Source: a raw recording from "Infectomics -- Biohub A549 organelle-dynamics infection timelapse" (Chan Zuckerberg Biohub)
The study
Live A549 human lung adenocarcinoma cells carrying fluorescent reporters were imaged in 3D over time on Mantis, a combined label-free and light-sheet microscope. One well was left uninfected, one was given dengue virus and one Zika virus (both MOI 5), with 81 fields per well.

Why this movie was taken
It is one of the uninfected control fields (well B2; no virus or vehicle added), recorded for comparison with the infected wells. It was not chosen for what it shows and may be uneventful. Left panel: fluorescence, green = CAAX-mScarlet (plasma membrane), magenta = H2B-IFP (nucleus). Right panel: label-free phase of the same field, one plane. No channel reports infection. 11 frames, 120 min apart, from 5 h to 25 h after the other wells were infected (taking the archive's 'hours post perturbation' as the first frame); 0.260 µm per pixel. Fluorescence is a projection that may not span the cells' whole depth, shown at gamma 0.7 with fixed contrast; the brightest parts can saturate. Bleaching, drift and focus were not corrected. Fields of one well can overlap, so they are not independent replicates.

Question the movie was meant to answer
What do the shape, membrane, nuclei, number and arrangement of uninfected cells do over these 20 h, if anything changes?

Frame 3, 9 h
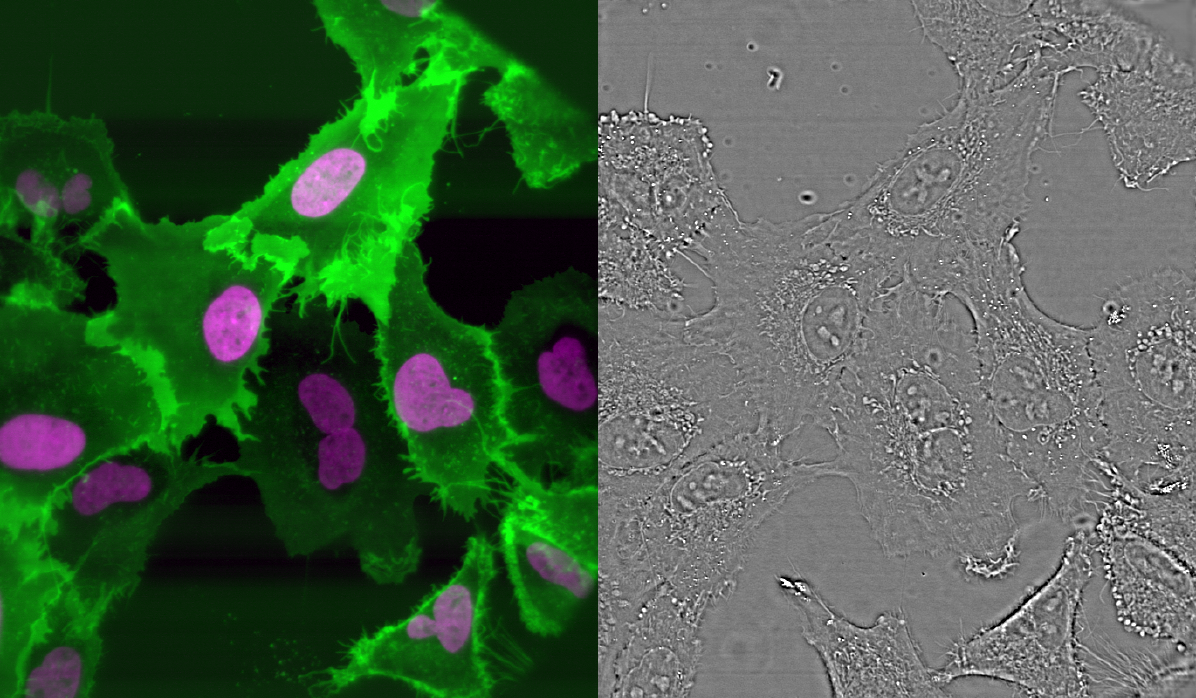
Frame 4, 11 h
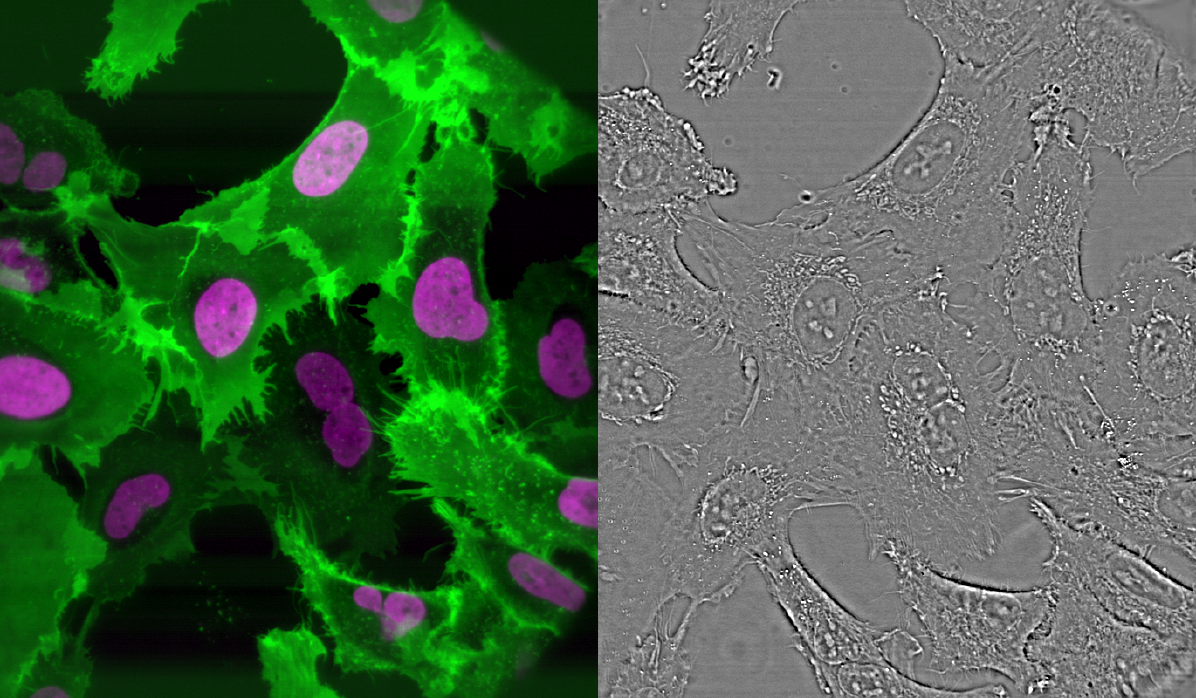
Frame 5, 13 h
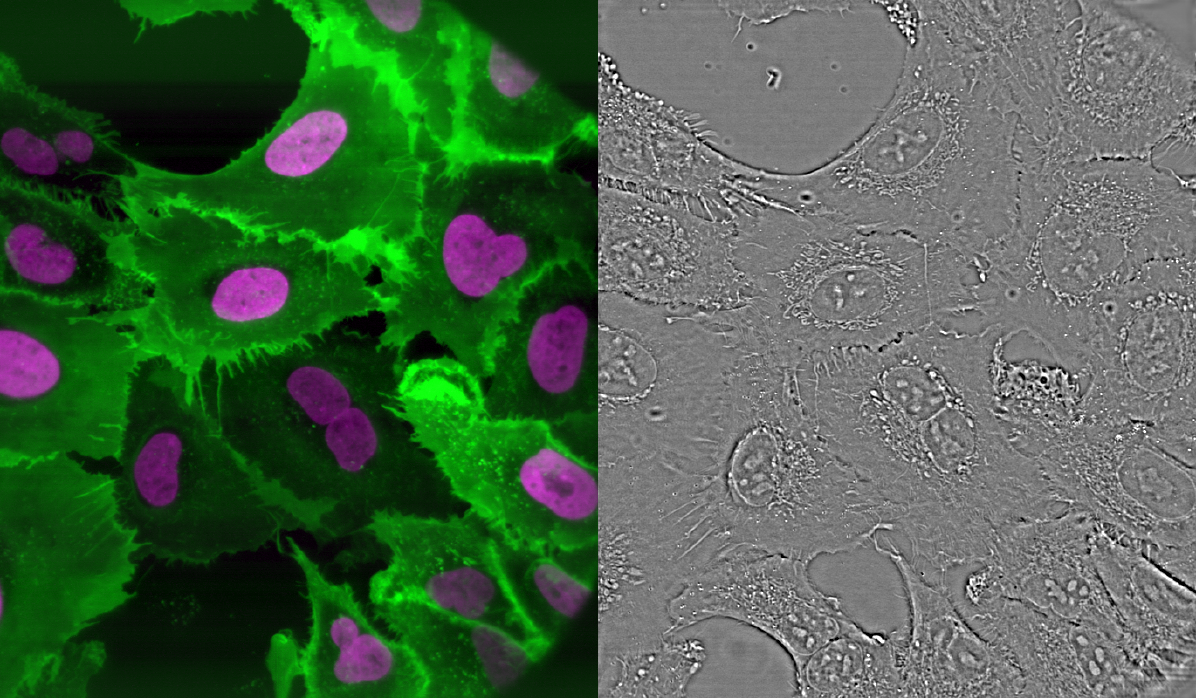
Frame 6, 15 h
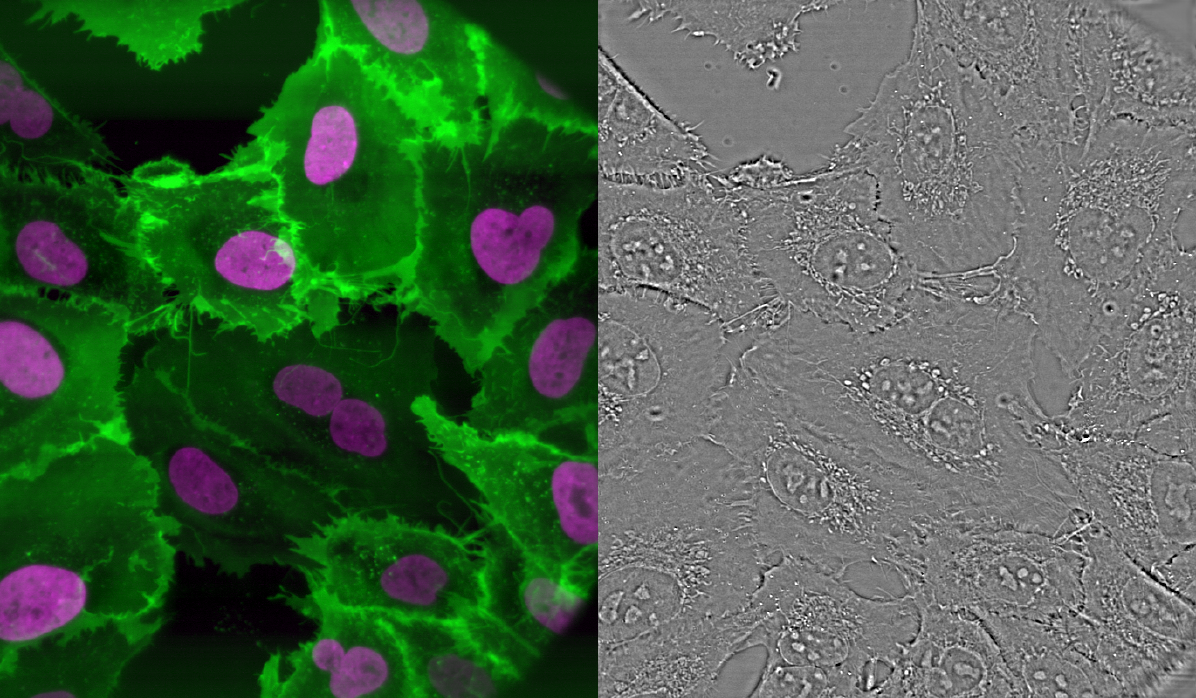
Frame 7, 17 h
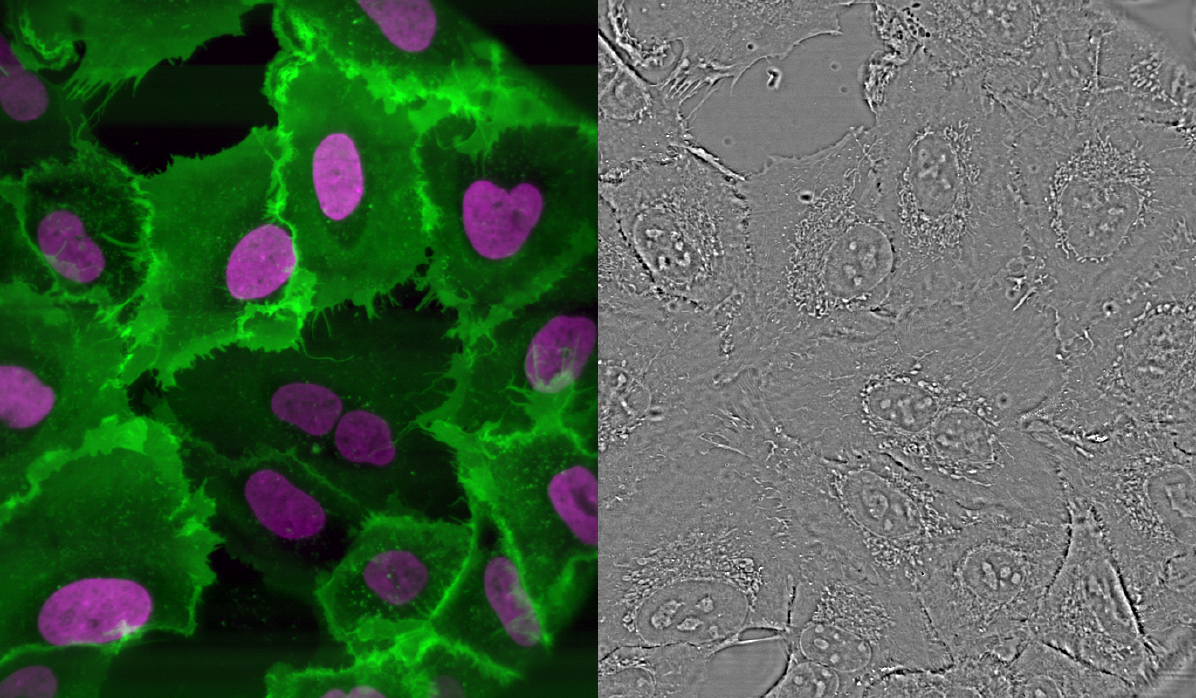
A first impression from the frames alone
The coupled nuclear pair turns persistently in one sense by roughly a quarter turn over about 16 h. Seen: the notes follow whether the two nuclei touch but not their orientation. The line joining them is steep at 9-11 h, oblique at 13-17 h, nearly level at 19-21 h, and tilted the opposite way at 23-25 h. By eye this is about 100 degrees counterclockwise as displayed. It shows no clear reversal after 9 h, with a possible pause at 19-21 h, while the pair's centre moves little. The granule zone becomes elongated along the pair at about 19 h. Known: nuclei can be rotated by microtubule motors and actin flow through LINC complexes. Inference: the nuclei and their perinuclear organelles may turn as one mechanical unit, either by internal torque or because the cell's long axis is reoriented by its neighbours. A persistent direction over many hours would be less expected from random nuclear jitter.

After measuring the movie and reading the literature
Paired nuclei turn as their cell reorients
In one uninfected cell with two nuclei, the line joining the nuclei turned about 110 degrees, mostly in one direction, over 16 hours while the cell's own outline turned the same way, so a separate spin of the nuclei is not needed to explain it, though the cause was not tested.

The tests that would settle this, finer sampling, many binucleate cells and disruption of motors or LINC, are not possible here. What follows rests on one cell, and the step-by-step coupling test did not support a tight link.

The first reader saw the two touching nuclei of a dim, uninfected A549 cell turn steadily one way. That is real. The joining line goes from -76 degrees at 9 h to +34 at 25 h, 110 degrees counterclockwise, in 7 of 8 steps. A fixed speck shows no drift, the overlapping field gives matching angles for the same cell, and the single-plane phase panel shows the turn, so projection did not make it. Texture argues against an exchange of nuclei and shows each nucleus turning the same way, though in the last interval they turn slightly back, so the unit is not rigid. Before 9 h the pair turned about 18 degrees the other way, and its centre later moved 14 um, so the motion is not a turn on the spot.

The nuclei turn while their cell turns. Over the same 16 h the outline turned 154 degrees by hand and 101-130 by four automatic settings, in the same sense. The border with a second dim cell turned too, as that cell's nucleus moved 124 degrees round the pair. From 13 to 23 h the outline was ahead of the nuclei in 6 of 6 frames by every method. This is close to what the reader named as refuting an internal torque: an axis that copies the cell outline.

Several measurements go the other way. Pair and outline steps are poorly correlated (r -0.07 to 0.51); the pair is ahead of the outline at 11 h; the last outline is uncertain; and a fixed delay appears by hand tracing but in only two of four automatic settings. Neighbour and pair steps are uncorrelated, so pushing by the neighbour is untested. Cell reorientation carrying the nuclei is therefore inferred at about 70%.

The steady direction is modest evidence. Randomly signed steps reach this range in 2.9% of trials before allowing for selection, and 2 of 20 mononucleate tracks drifted 90 degrees or more. The only other binucleate cell followed turned out and back, net -4 degrees: 1 of 2 cells.

No paper accompanies the data. The nearest opened work, on turning cell pairs and their nucleus-nucleus axis (PMC4824460), concerns two cells on patterns. What is left as new is a single binucleate example, of low interest.

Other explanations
1. Internal torque on the nuclei (motors, actin flow, LINC), at least partly independent of cell shape: about 17%. For: both nuclei turn by texture; the pair turns 35-43 degrees more than the automatic outline in frames 5-11; steps poorly correlated. Against: the outline starts ahead, so the excess looks like catching up; the other binucleate cell turned back. No motor or cytoskeletal marker.
2. Chance run of small turns: about 12%. Sign-randomised steps reach this range in 2.9% of trials before allowing for choosing this cell; 2 of 20 elongated mononucleate tracks also drifted 90 degrees or more (links not individually checked).
3. Drift, stage rotation, projection or identity swap: about 1%.
4. Whole-neighbourhood vortex: not supported. Bearing changes about the pair, frames 3-11: dim lower neighbour +124, right-hand lobed nucleus +11, two upper bright nuclei -25 and -19 degrees.

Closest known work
Nearest opened: PMC4824460 (passages): cell pairs on micropatterns. Same: persistent turning of pairs, and a nucleus-nucleus axis whose orientation is tied to the cell-cell junction. Differs: two mononucleate cells on patterns, not two nuclei in one cell in a monolayer.
PMC9943890 (opened in passages): small free T84 clusters rotate persistently in one direction without imposed confinement. Differs: multicell clusters, no binucleate cell or nuclear-pair axis.
PMC5974301 (abstract opening only): actin cap needed for nuclear re-orientation during polarisation. Differs: perturbation study, no paired nuclei in the part read.
PMC4686989 (abstract opening only): model of coherent rotation under confinement.
What is left as new: only that one binucleate A549 cell's nuclear pair axis follows this pattern. Searches for nuclear rotation and binucleate turning found nothing closer, but they match titles and abstracts of open papers only, so absence is weak.

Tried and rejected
Stage drift. Identity swap. Neighbour directly pushing: step correlation r 0.13, no support. A firm one-frame delay: not robust to the outline method. Automatic outlines in frames 1-2 truncate the weak cell and were not used. First two-nucleus tracking in 002006 lost the pair after frame 3, and in 005003 lost it in four late frames; both replaced by blob positions or orientation. Patch-match test for overlap of other fields was not diagnostic except for 005003. My earlier hand sum of nucleus B's H2B turning (+125) was wrong; it is +135.

